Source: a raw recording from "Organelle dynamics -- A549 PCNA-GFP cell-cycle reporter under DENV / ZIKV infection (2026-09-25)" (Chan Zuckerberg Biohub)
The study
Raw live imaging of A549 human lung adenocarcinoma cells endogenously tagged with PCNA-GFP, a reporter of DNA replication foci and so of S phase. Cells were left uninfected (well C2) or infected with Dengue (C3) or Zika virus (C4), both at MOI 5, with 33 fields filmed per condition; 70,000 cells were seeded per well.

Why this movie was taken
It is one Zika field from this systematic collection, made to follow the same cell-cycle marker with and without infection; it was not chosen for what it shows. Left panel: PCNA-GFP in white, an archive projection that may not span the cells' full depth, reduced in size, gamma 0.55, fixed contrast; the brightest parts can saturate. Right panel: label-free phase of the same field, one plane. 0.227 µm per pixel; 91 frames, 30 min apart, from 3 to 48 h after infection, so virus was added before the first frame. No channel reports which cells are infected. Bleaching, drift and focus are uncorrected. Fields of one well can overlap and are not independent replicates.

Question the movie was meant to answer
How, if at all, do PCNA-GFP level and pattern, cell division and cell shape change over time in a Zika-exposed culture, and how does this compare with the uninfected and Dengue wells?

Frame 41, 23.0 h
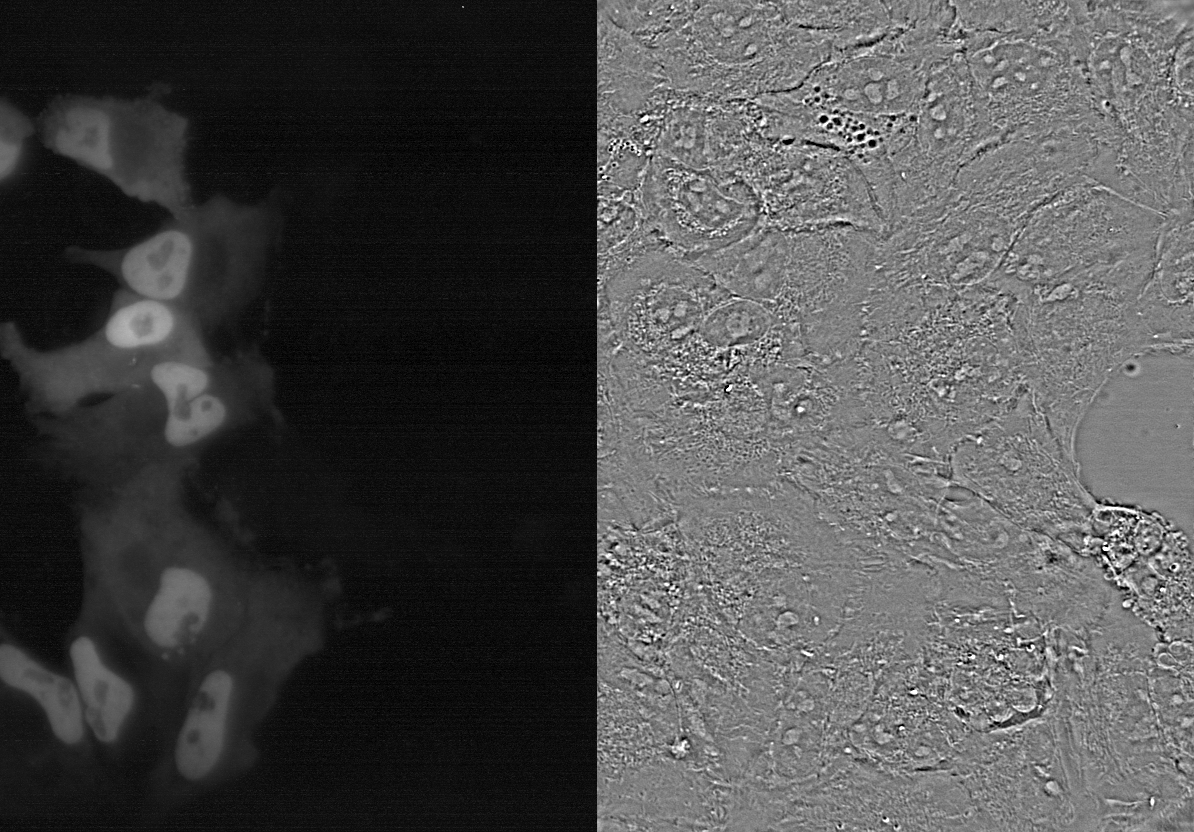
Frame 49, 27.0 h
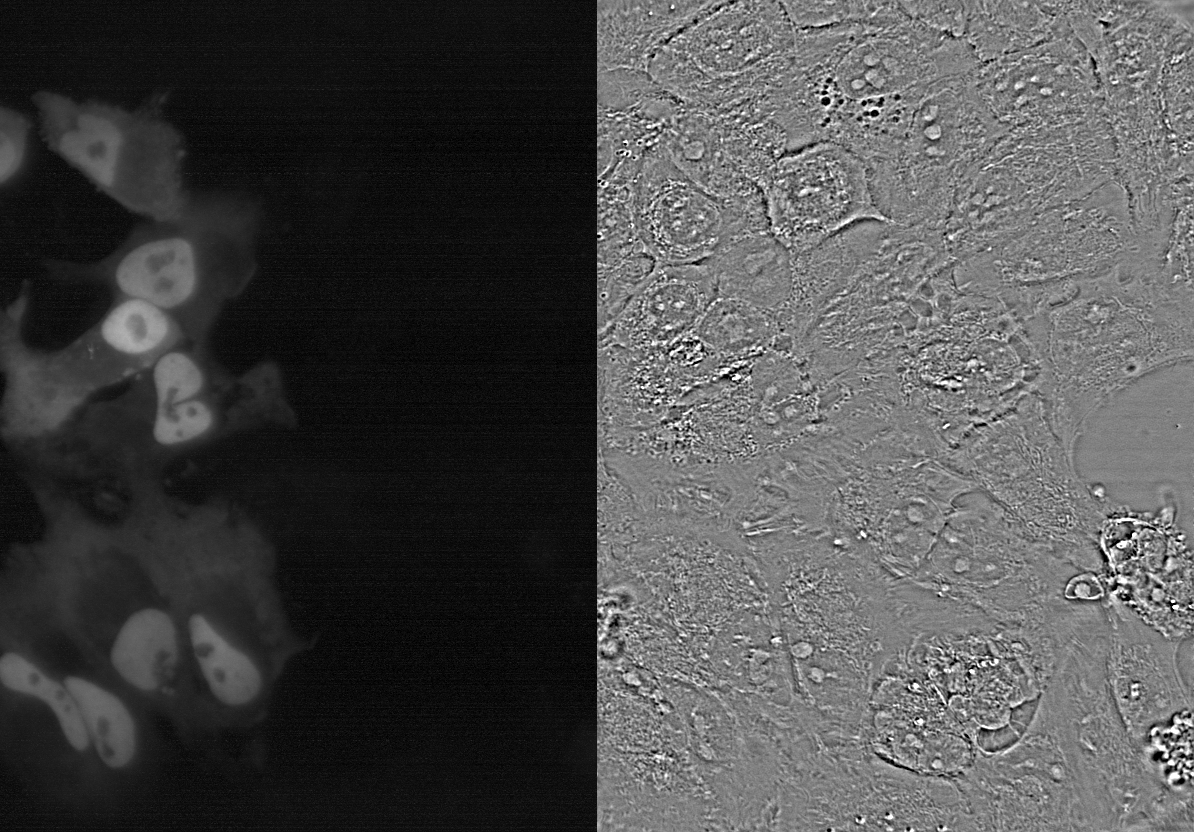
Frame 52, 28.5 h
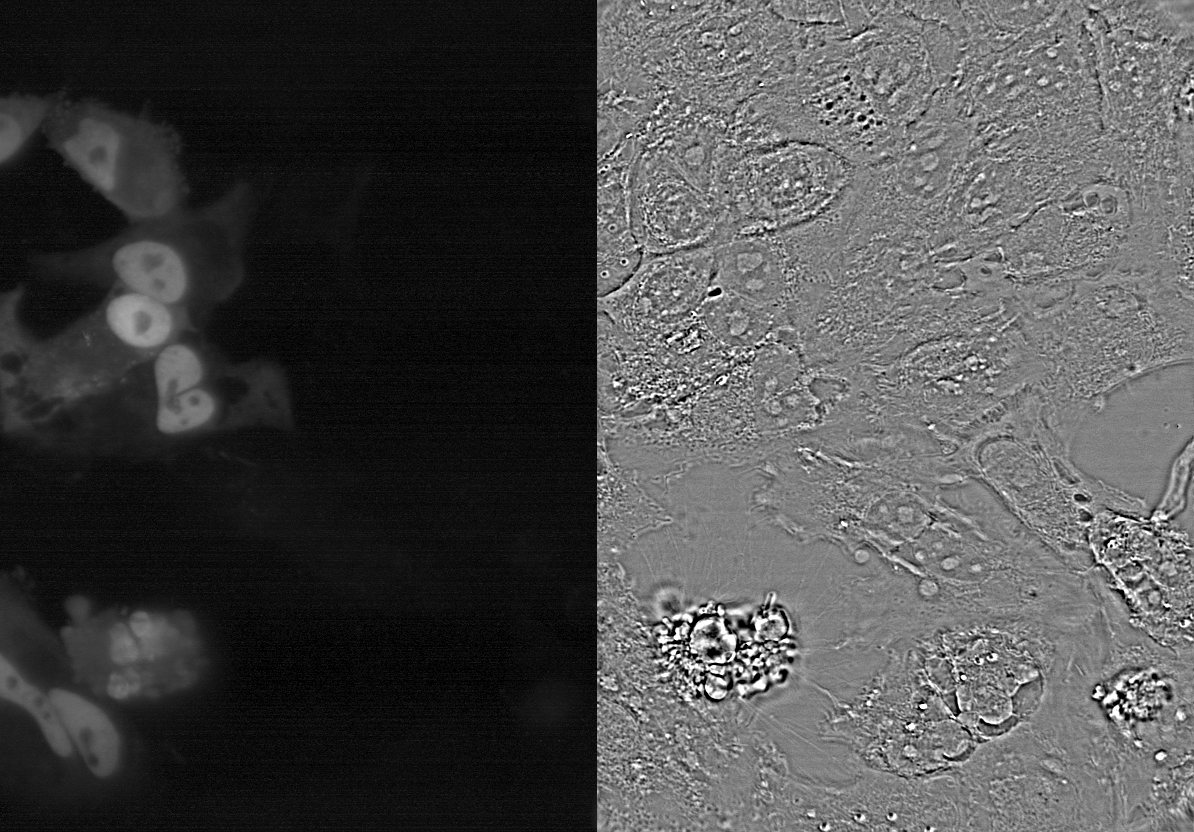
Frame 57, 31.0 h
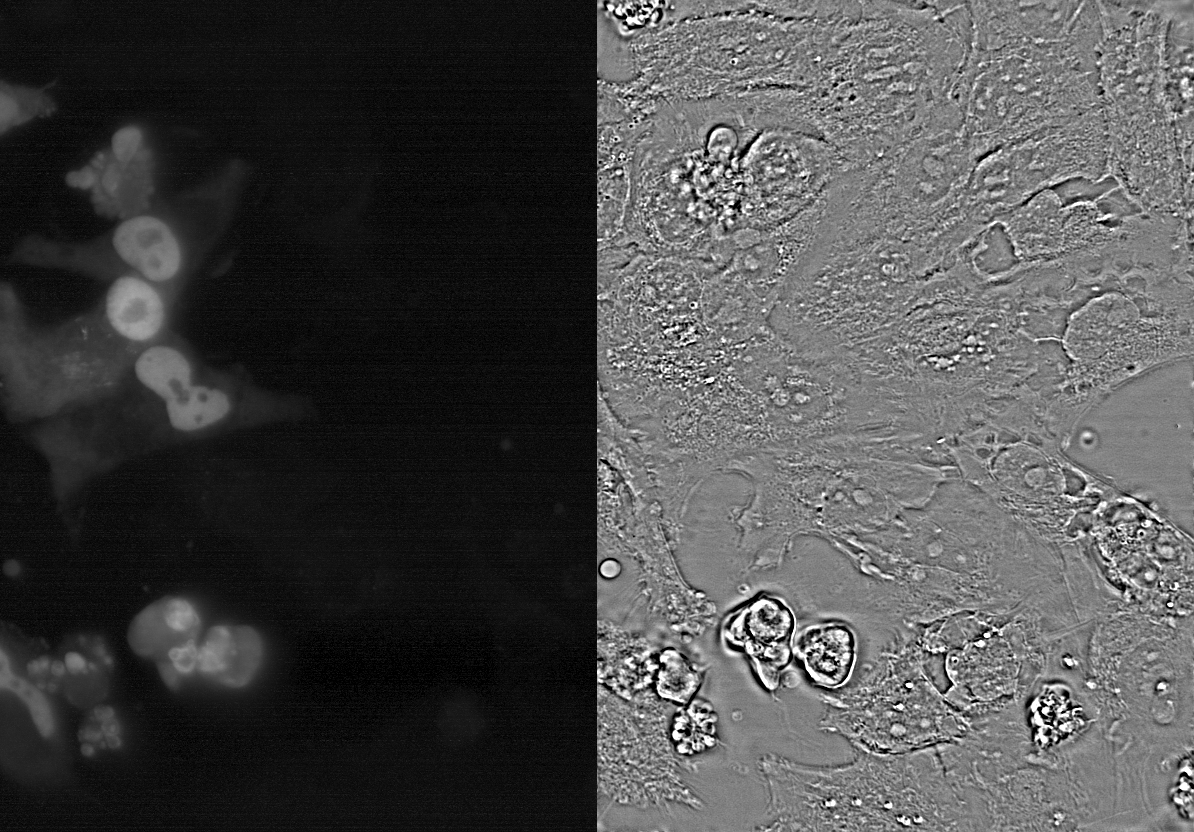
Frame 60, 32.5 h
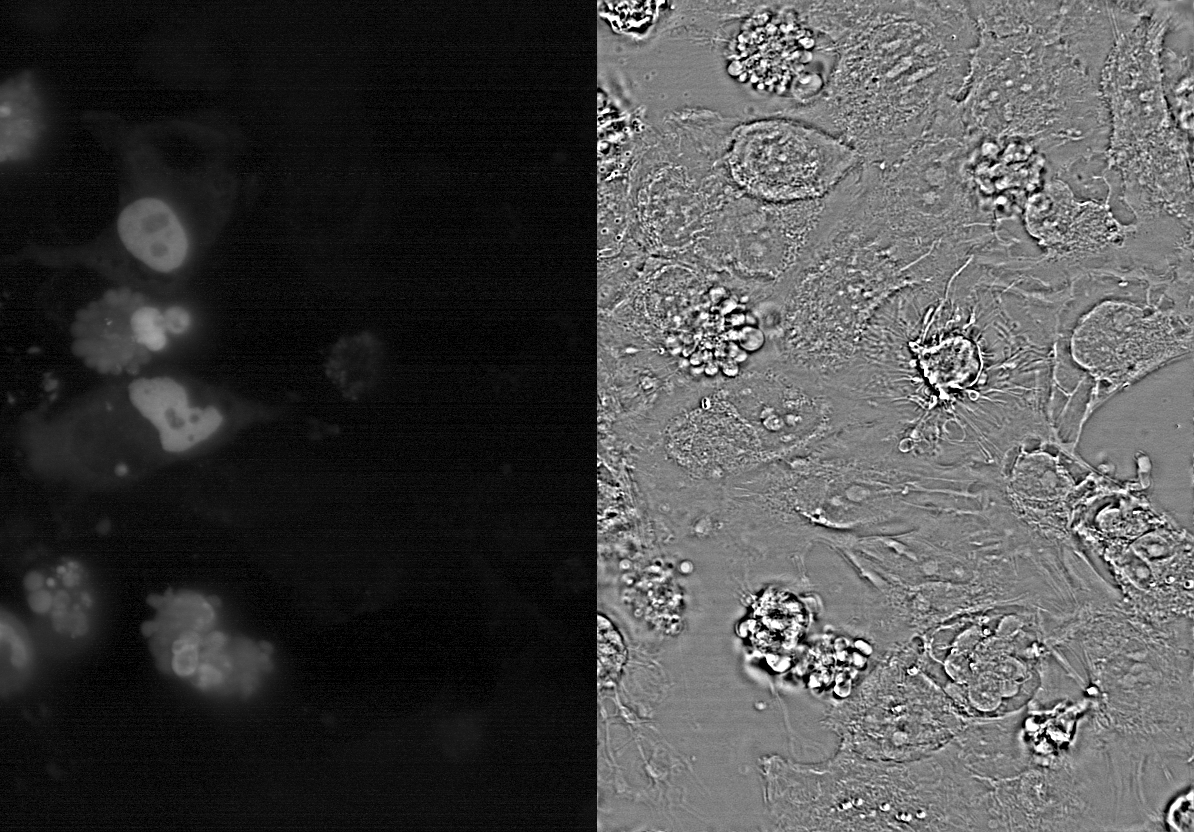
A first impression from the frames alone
PCNA-poor, granular perinuclear zones grow on one side of nuclei hours before collapse. Seen: rounded areas of reduced cytoplasmic PCNA lie beside the nuclei by 23 h, and at least one enlarges by 27 h before those cells die. Cytoplasmic PCNA acts here as a negative stain of volume filled by membranes. Established: Zika replication membranes gather near the nucleus. Inference: these may be viral ER compartments, visible without a viral label. Normal centrosomal organelles, a vacuole or local thinning could look similar.

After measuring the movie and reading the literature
Dark zones grow beside nuclei in Zika-exposed cells
In about 8 of 11 readable cells or cell clusters from two fields of one Zika-exposed well, and in none of 8 uninfected or 6 dengue-exposed ones, a rounded patch that partly excludes the dissolved fluorescent protein lies beside the nucleus, most likely the virus's known membrane factory, although nothing in the movie labels the virus.

Untested first: no marker identifies virus, ER, Golgi or centrosome, so what fills the zones is inferred. Each condition is one well.

Seen: PCNA-GFP outside the nucleus fills the cytosol, and in Zika-exposed cells a rounded patch beside the nucleus is dimmer. I cropped every readable nucleus at two times in six movies, shuffled the crops and scored them before showing the key. A clear enclosed zone was present in 9 of 18 Zika crops, 0 of 15 uninfected and 0 of 11 dengue, or about 8 of 11, 0 of 8 and 0 of 6 cells or touching clusters. I recognised some Zika cells, so this was only partly blind. The two Zika fields share a well and may overlap.

Growth is narrower than presence. It is measured in one cell, from 58 to 261 um2 between 23 and 28 h, with the dip deepening from 0.46 to 0.70. Its sister gains a zone between f44 and f49. Two other cells gave no rise in area, one zone was gone 4 h later and another weakened. The growing cell also had a shallow broad dip before the compact disc. 'Granular' failed: phase texture was lower inside its zone.

Single-number tests also went against a simple claim. Three uninfected profiles reached 0.38-0.41 and one dengue cell 0.36-0.49, inside the Zika range of 0.30-0.70, and the juxtanuclear minimum/rim ratio did not separate groups. The case rests on enclosed shape, count and literature, not on depth.

Could the processing create it? The projection may omit part of the depth, so an object or a locally thinner cell could look dim, and nuclear glare may hide zones in controls, whose nuclei are often brighter. Display scaling and bleaching cannot make a within-frame dip; I undid the gamma, and background stayed at 83-93 in the measured main frames. Averaging between frames was not applied; my smoothing was about 0.3-0.5 um, far below zone size. Excerpting two fields and two times for the count could mislead about frequency.

Known result: Zika gathers ER into a viroplasm beside a bean-shaped nucleus by 24 h (PMC8699624), and live ER imaging shows it forming over 16-28 h (PMC10754076). That is the likeliest identity, about 80%. New is only the unlabelled negative contrast with PCNA-GFP in A549 cells.

One indented nucleus (1 cell) lost and partly regained nuclear PCNA without dividing, resembling rupture and resealing. No valid frequency test was obtained, and the indented neighbour showed no such loss. Cause is unproven.

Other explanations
1) Normal Golgi/centrosome/ER region, perhaps unusually visible: about 10%. Control dips exist: 0.20-0.27 in 6L and 8D, 0-0.12 in most; but 0.38 (7R f36), 0.38 (8U2 f34) and 0.41 (6L2 f46), overlapping the Zika range 0.30-0.70; dengue cell 9a 0.36-0.49, with the minimum about 11 um out. Depth alone therefore does not separate the groups. Published control ER-rich regions have a similar area to the viral compartments but hold less ER, which keeps this rival alive. Against: 0 of 15 control crops had a clear enclosed zone. 
2) Thinning, spreading or shrinkage before death: about 5%. Against: the dark part is beside the nucleus with a brighter rim outside, and A1's compact zone is seen 5 h before collapse. 
3) Vacuole: about 3%. Against: 40-66% of rim signal remains in A1 and no refractile boundary is seen in phase. 
4) Projection, focus, glare or display: about 2% as the whole explanation; see full report.

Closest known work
Nearest, opened: PMC8699624: in SNB19 cells Zika condenses the ER into one toroidal or spherical viroplasm beside the nucleus (79% of infected cells at 24 h, 23% at 12 h), the nucleus typically 'bean-like' next to it; DENV2 forms similar ones, apparently more slowly. Same: place, time, shape, indentation. Differs: ER and viral labels, another cell line. 
PMC10754076 (opened): live ER imaging in HeLa, Zika ER clusters grow, merge and converge on the nucleus between about 16 and 28 h; compartments about 22% of cell area, as are matched control regions, with ER content 50.9% against 26.7%. Same: live growth and timing. Differs: ER reporter. 
PMC13517270 (opened by text search, no informative passage; abstract): NS3 drives a compartment-like ER structure. 
Abstract only: PMC8435300, viral factories of deranged ER; PMC7354628, viral protease cleaves nucleoporins; PMC3447744, cytomegalovirus kidney-shaped nucleus. 
Left as new: only that soluble PCNA-GFP appears to show such a zone in A549 cells by negative contrast, without a viral label.

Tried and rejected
Whole-field hole-filling flagged gaps between cells. All-angle ray dips in hand polygons overlapped: control 6R f30 0.50 (bright neighbour), 8U f44 0.33, 8U f26 0.44 (failed mask), 6L2 f36 0.32, against A1 f30 0.37 before any compact zone and A2 f44 0.17. Juxtanuclear minimum/rim did not separate the groups: Zika 0.34-0.68, uninfected 0.28-0.81, dengue 0.42-0.82, with polygon edges and merged masks dominating. Low-fraction was 0.93-0.95 in mature A1, but only 0.22 in A2 f51 and 0.24 in B1 f38, while controls 6R f16 and 8U f44 reached 0.48 and 0.37. Directed profiles were hand-placed and unblinded. A call meant as a first rupture screen returned nothing; later screens missed the known case and are not used as negatives. The first version of this report said GFP in the zone was 30-50% of rim and that three cells in C4_0355 grew zones; both are corrected here.

